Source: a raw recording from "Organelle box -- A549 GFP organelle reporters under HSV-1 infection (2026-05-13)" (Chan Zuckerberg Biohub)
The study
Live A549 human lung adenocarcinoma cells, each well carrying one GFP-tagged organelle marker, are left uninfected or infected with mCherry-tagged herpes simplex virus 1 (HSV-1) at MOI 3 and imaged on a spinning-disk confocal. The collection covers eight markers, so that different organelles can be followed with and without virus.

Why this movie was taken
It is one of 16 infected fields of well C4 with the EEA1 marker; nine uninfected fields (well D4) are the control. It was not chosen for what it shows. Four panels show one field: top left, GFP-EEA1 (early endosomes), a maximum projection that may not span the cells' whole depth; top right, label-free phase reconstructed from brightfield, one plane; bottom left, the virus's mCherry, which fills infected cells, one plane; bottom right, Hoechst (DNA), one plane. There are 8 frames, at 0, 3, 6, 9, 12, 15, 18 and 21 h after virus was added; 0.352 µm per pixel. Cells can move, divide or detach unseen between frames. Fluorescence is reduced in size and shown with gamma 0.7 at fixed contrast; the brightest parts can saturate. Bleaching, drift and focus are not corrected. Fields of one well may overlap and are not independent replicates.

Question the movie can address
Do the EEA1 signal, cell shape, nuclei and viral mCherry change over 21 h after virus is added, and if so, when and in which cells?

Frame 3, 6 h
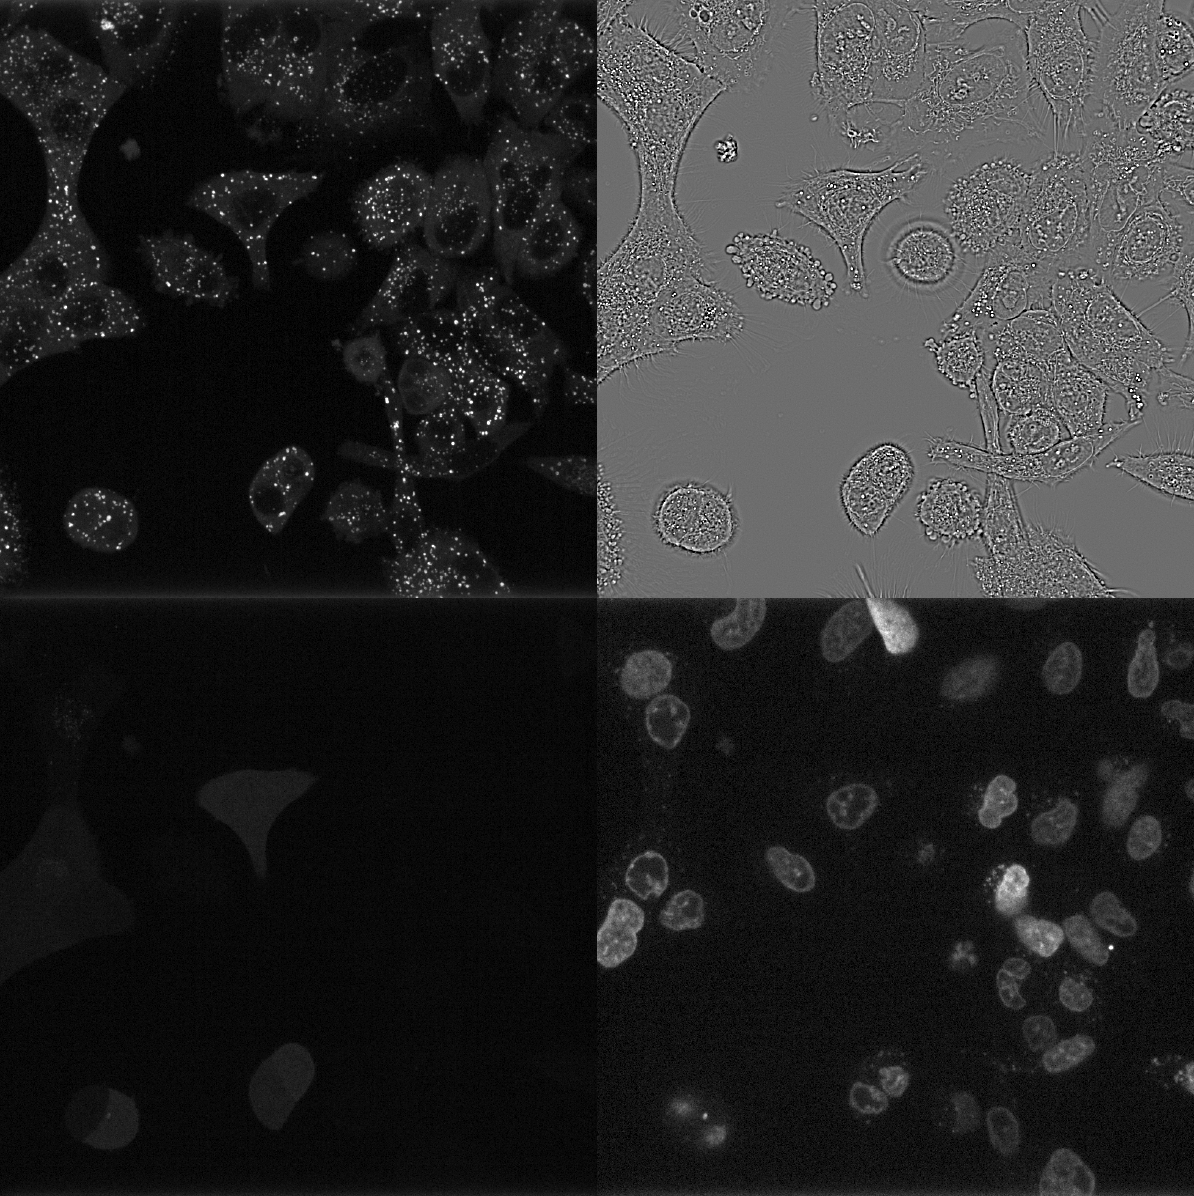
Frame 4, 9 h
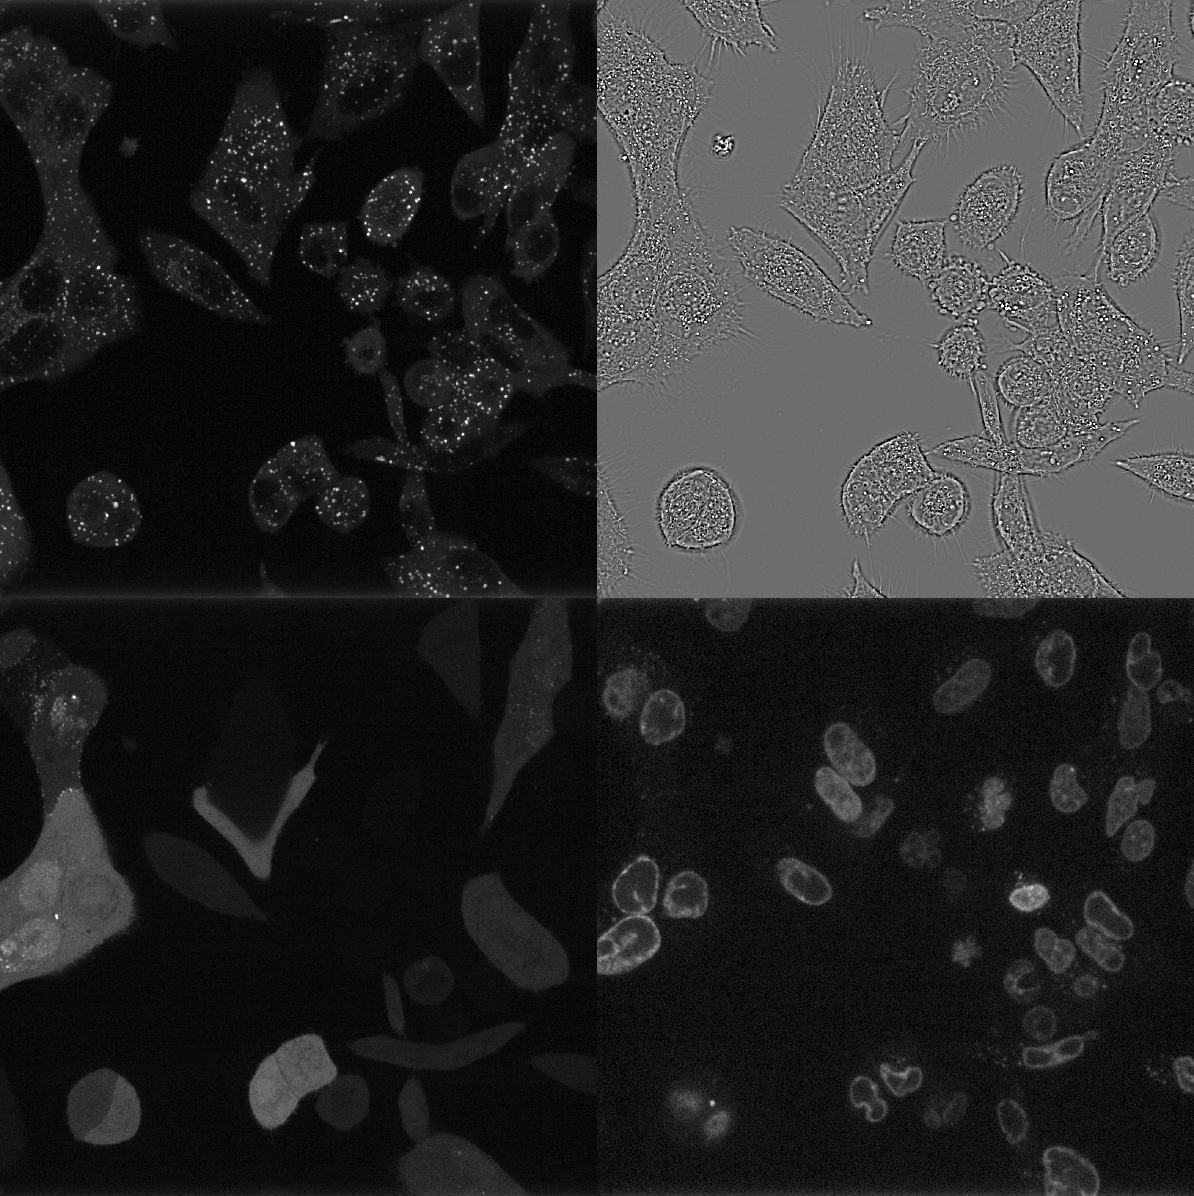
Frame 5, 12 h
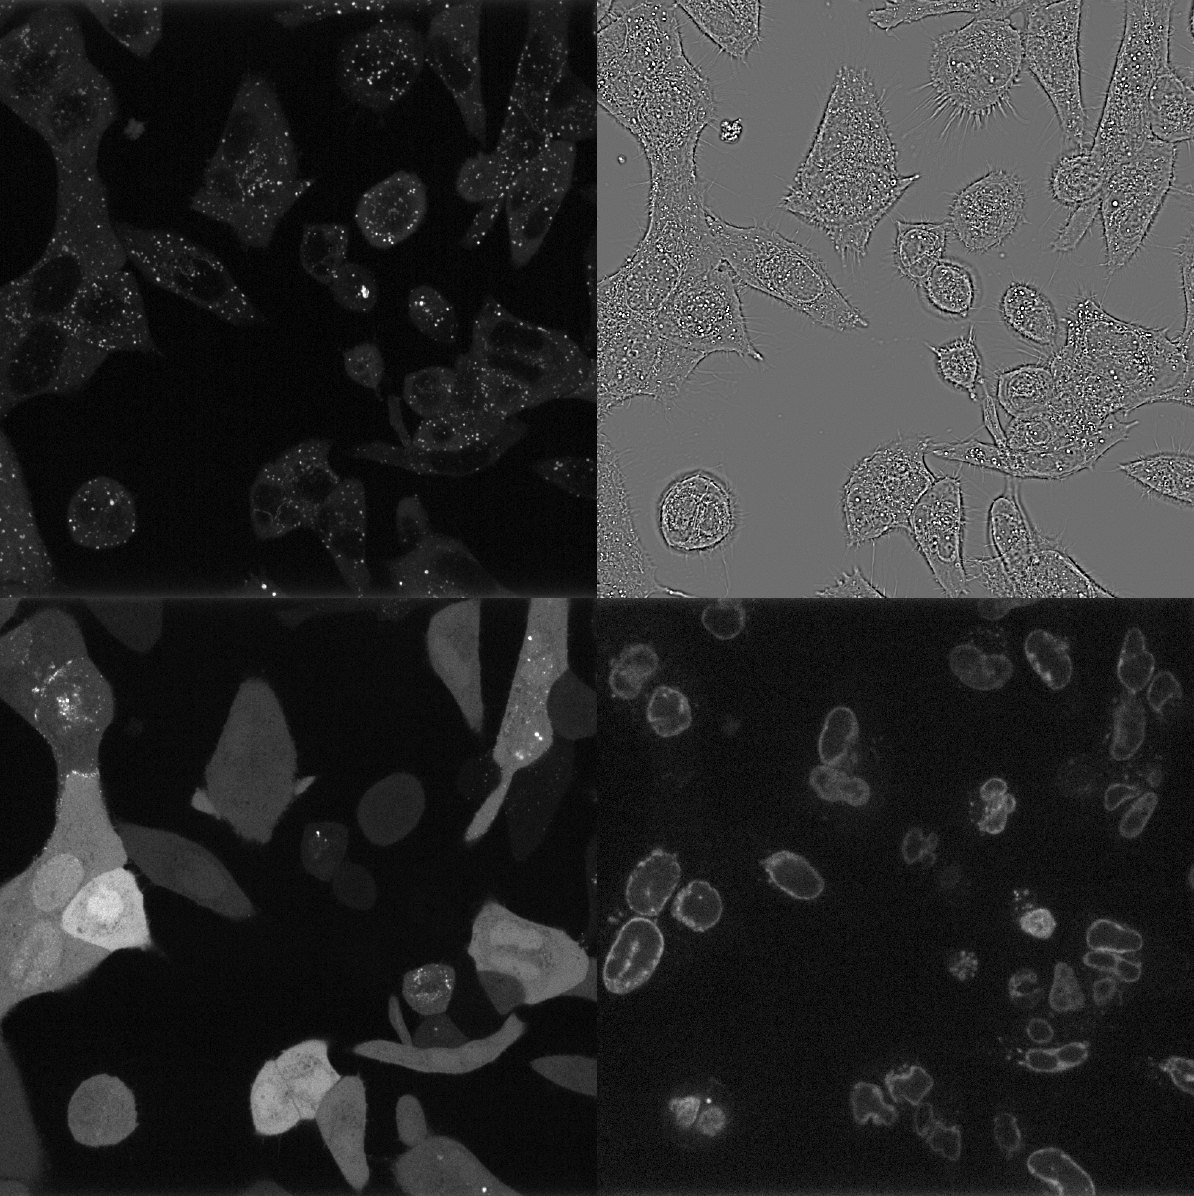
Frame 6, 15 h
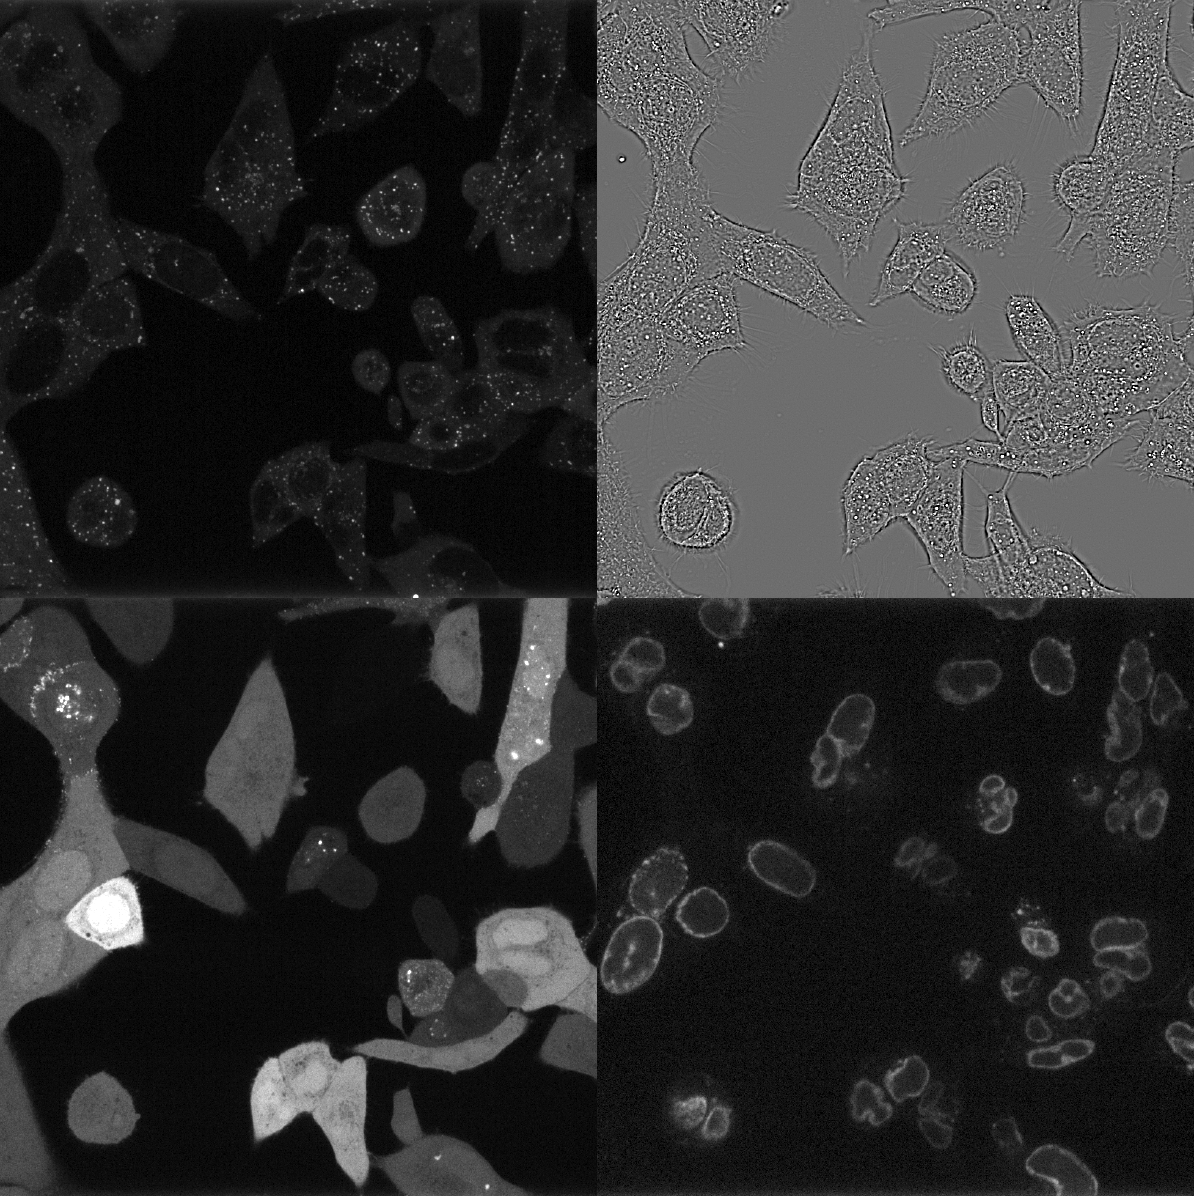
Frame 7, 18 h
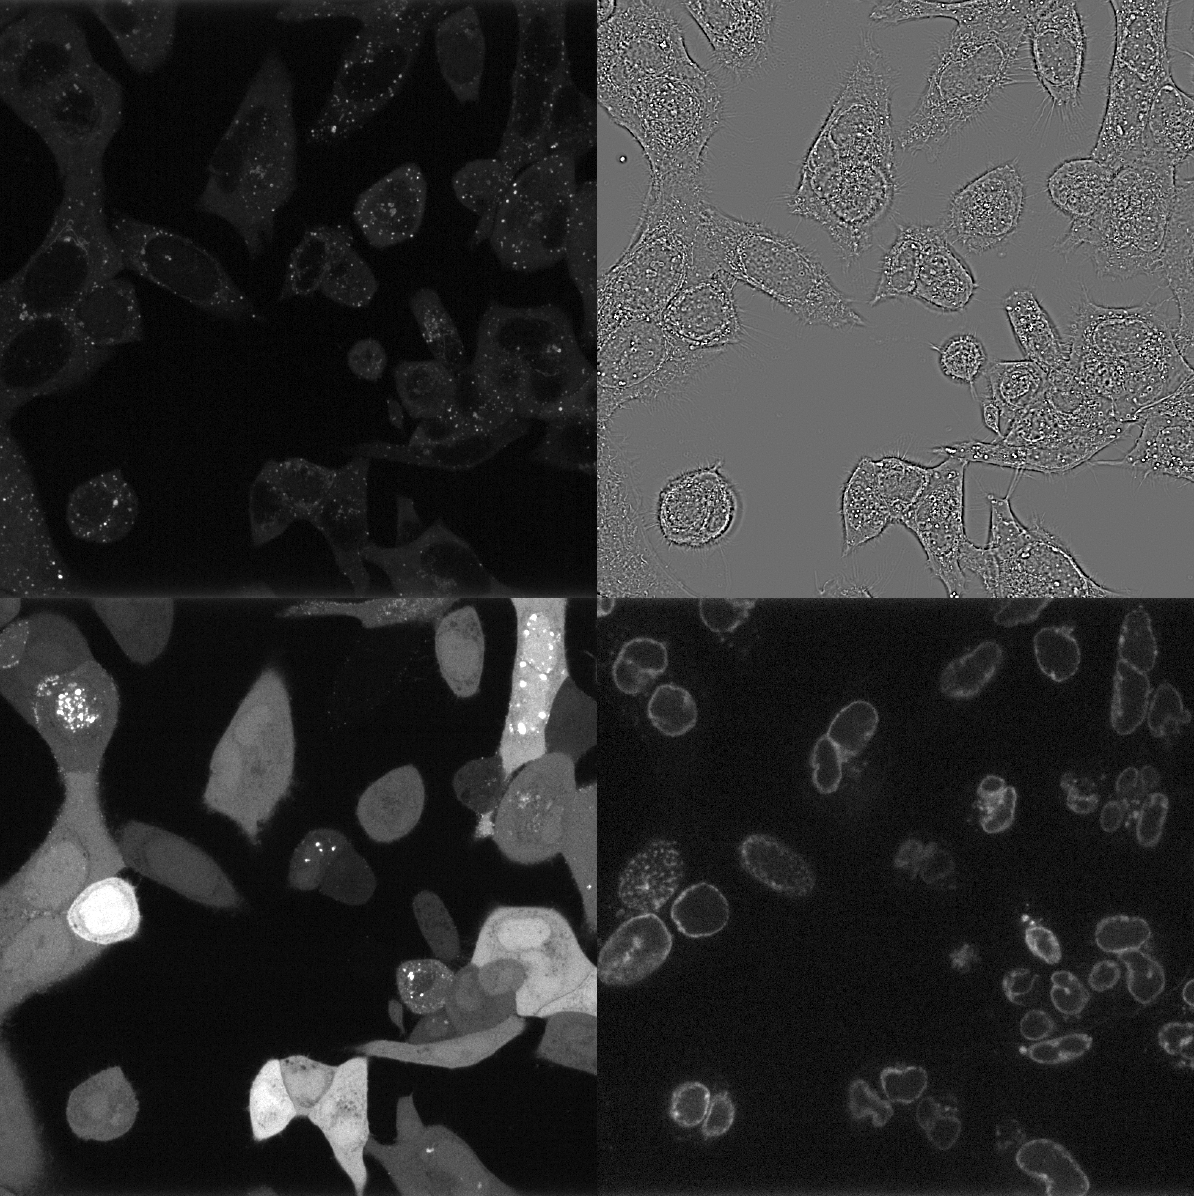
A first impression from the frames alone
EEA1 leaves scattered endosomes at cell-specific rates not simply set by reporter level. Seen: bright puncta fade from about 6–9 h onward; summed punctate signal is about 15% of its start by 21 h, against over 80% in uninfected fields. The oval cell keeps puncta longer than the large neighbour with broadly similar mCherry, and the dim spindle loses puncta early. Diffuse GFP falls only about as much as in controls. Inference: membrane recruitment of EEA1 drops, perhaps through reduced PI3P or Rab5 activity, rather than by simple bleaching. Cell thickness and projection depth confound individual cells.

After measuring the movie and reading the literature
Early-endosome marker dots fade during herpes infection
In three of three herpes-infected fields the bright dots marking early endosomes fell to about one sixth of their starting density by 21 hours, against about four fifths in three uninfected fields, but whether the marker leaves endosomes, is destroyed, or the endosomes vanish was not tested.

What causes the loss cannot be tested here: that needs full-depth stacks, endogenous EEA1, a PI3P or Rab5 probe, a second endosome marker and a GFP blot. One result also runs against simple release into the cytosol. From 9 to 21 h diffuse GFP falls to 76-83% in infected fields, against 94-95% in two controls.

EEA1 is a tether held on early endosomes by PI3P and Rab5 (established). Uninfected A549 cells here keep dense GFP-EEA1 dots for 21 h; infected cells do not. Per cell area, punctate signal at 21 h is 16-19% of its start in 3 of 3 infected fields and 80-81% in 3 of 3 controls, across an eightfold range of thresholds. All 13 tracked infected components lose it between 9 and 21 h. Most of the decline falls between 6 and 15 h, around mCherry onset. Over the whole 21 h diffuse signal ends at 67-79% infected and 71-82% control, so bleaching is not the cause; bleed-through is not supported. The maximum projection may miss depth in rounded cells, and spots blur more in infected fields. That may change the size of the effect and the ranking of cells, but seems too little for a sixfold loss.

The cell-by-cell claim is weaker. The oval keeps 37% of its 9 h density and its large neighbour 16% with similar mCherry, as the reader saw, but the oval starts brighter and is compact. The spindle does not lose puncta early: it holds to 12 h and falls by 15 h. Retention is unrelated to 9 h mCherry but lower where 21 h mCherry is higher; tiles vary by field. Independence from reporter level is not shown.

The best reading is that a smaller share of the reporter sits on bright endosomes. Release, protein loss and loss of endosomes remain open. Nuclear GFP relative to its surround rises from 0.36-0.43 to 0.69-0.85 with controls flat, which fits cleaved GFP or rounding in projection. VPS34 inhibition strips EEA1 without degrading it, so PI3P loss is plausible but untested.

Four infected cells in two fields show clear EEA1-GFP filaments. One goes from dots to filaments to few dots; the others do not establish that order. This is by eye.

The record reports none of this. The nearest paper opened describes EEA1 endosomes gathering by the nucleus and later spreading in HSV-1 infection; the timed loss of puncta and the filaments are what remains new. All fields come from one infected and one control well.

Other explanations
1. Simple bleaching: about 3%. Controls on the same schedule and display keep 80% of punctate signal per area.
2. Focus, projection or averaging: about 10% as main cause. The GFP is a maximum projection that may omit depth; rounded cells could put endosomes outside it, and overlapping spots can merge, lowering counts. Spots of matched amplitude widen from 1.60-1.71 to 1.95-2.02 px infected and from 1.59-1.65 to 1.72-1.79 px control, so some blur is real. Against it as the whole cause: flat and compact cells both lose puncta, and sharp spots and filaments remain at 21 h. It could change the size of the effect and the ranking of cells.
3. Loss of total GFP-EEA1 by host shutoff or degradation: about 45% as a major part. Broad late host-protein loss is known (PMC7539533); diffuse GFP falls to 0.76-0.83 from 9 to 21 h against 0.94-0.95 in two controls. Nucleus/ring GFP rises from 0.36-0.43 to 0.69-0.85 infected and stays 0.34-0.46 in controls, which fits cleaved GFP or rounding in projection. Against it alone: puncta fall much more than diffuse.
4. mCherry bleed-through sustaining diffuse GFP: not supported, rho -0.25 to +0.06.
5. Selective detachment of punctum-rich cells: not enough; 13 of 13 tracked components lose puncta themselves.
6. Physical loss, fusion or maturation of early endosomes: about 30%; not separable with one marker.
7. Well effect (one infected, one control well): cannot be excluded by these movies.
Figures overlap because causes can act together.

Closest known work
Nearest: PMC7948757 (opened), HSV-1 timestamp reporter. Rab4a in a reporter line and endogenous EEA1 in fixed cells cluster beside the nucleus, then spread late. Same: HSV-1 remodels EEA1 endosomes by stage. Differs: relocation; no loss of EEA1 puncta in the passages read (its Fig. S3B caption is the one to check). Left as new: the size and time course of punctate GFP-EEA1 loss in A549, and the rare filaments.
PMC8946653 (opened): VPS34 inhibition releases EEA1 from endosomes without degradation. A drug, no virus.
PMC7539533 (opened): HSV-1 proteome time course with late host-protein loss. No EEA1 match in the text; tables not available.
PMC8262985 (opened): tubulated recycling endosomes in HSV-1-infected, CHMP4C-depleted cells; transferrin receptor, not EEA1.
PMC12607867 (opened): ICP0/CIN85 structures carry Rab5 and other markers; no EEA1 match in the text.
PMC11445146 (abstract opening only): early endosomal tubulation in cytomegalovirus infection; different virus.

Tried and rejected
Field-summed signal alone (mixes cell loss with punctum loss; replaced by per-area). First cell mask (too loose; tightened). Bleaching, mCherry bleed-through and threshold choice as causes. mCherry level as a clean predictor: sign and strength vary by field. Early loss in the spindle: contradicted. Diffuse loss equal to controls throughout: fails for 9-21 h. Filaments were not quantified. Searches for HSV-1 loss of EEA1 puncta found no match.

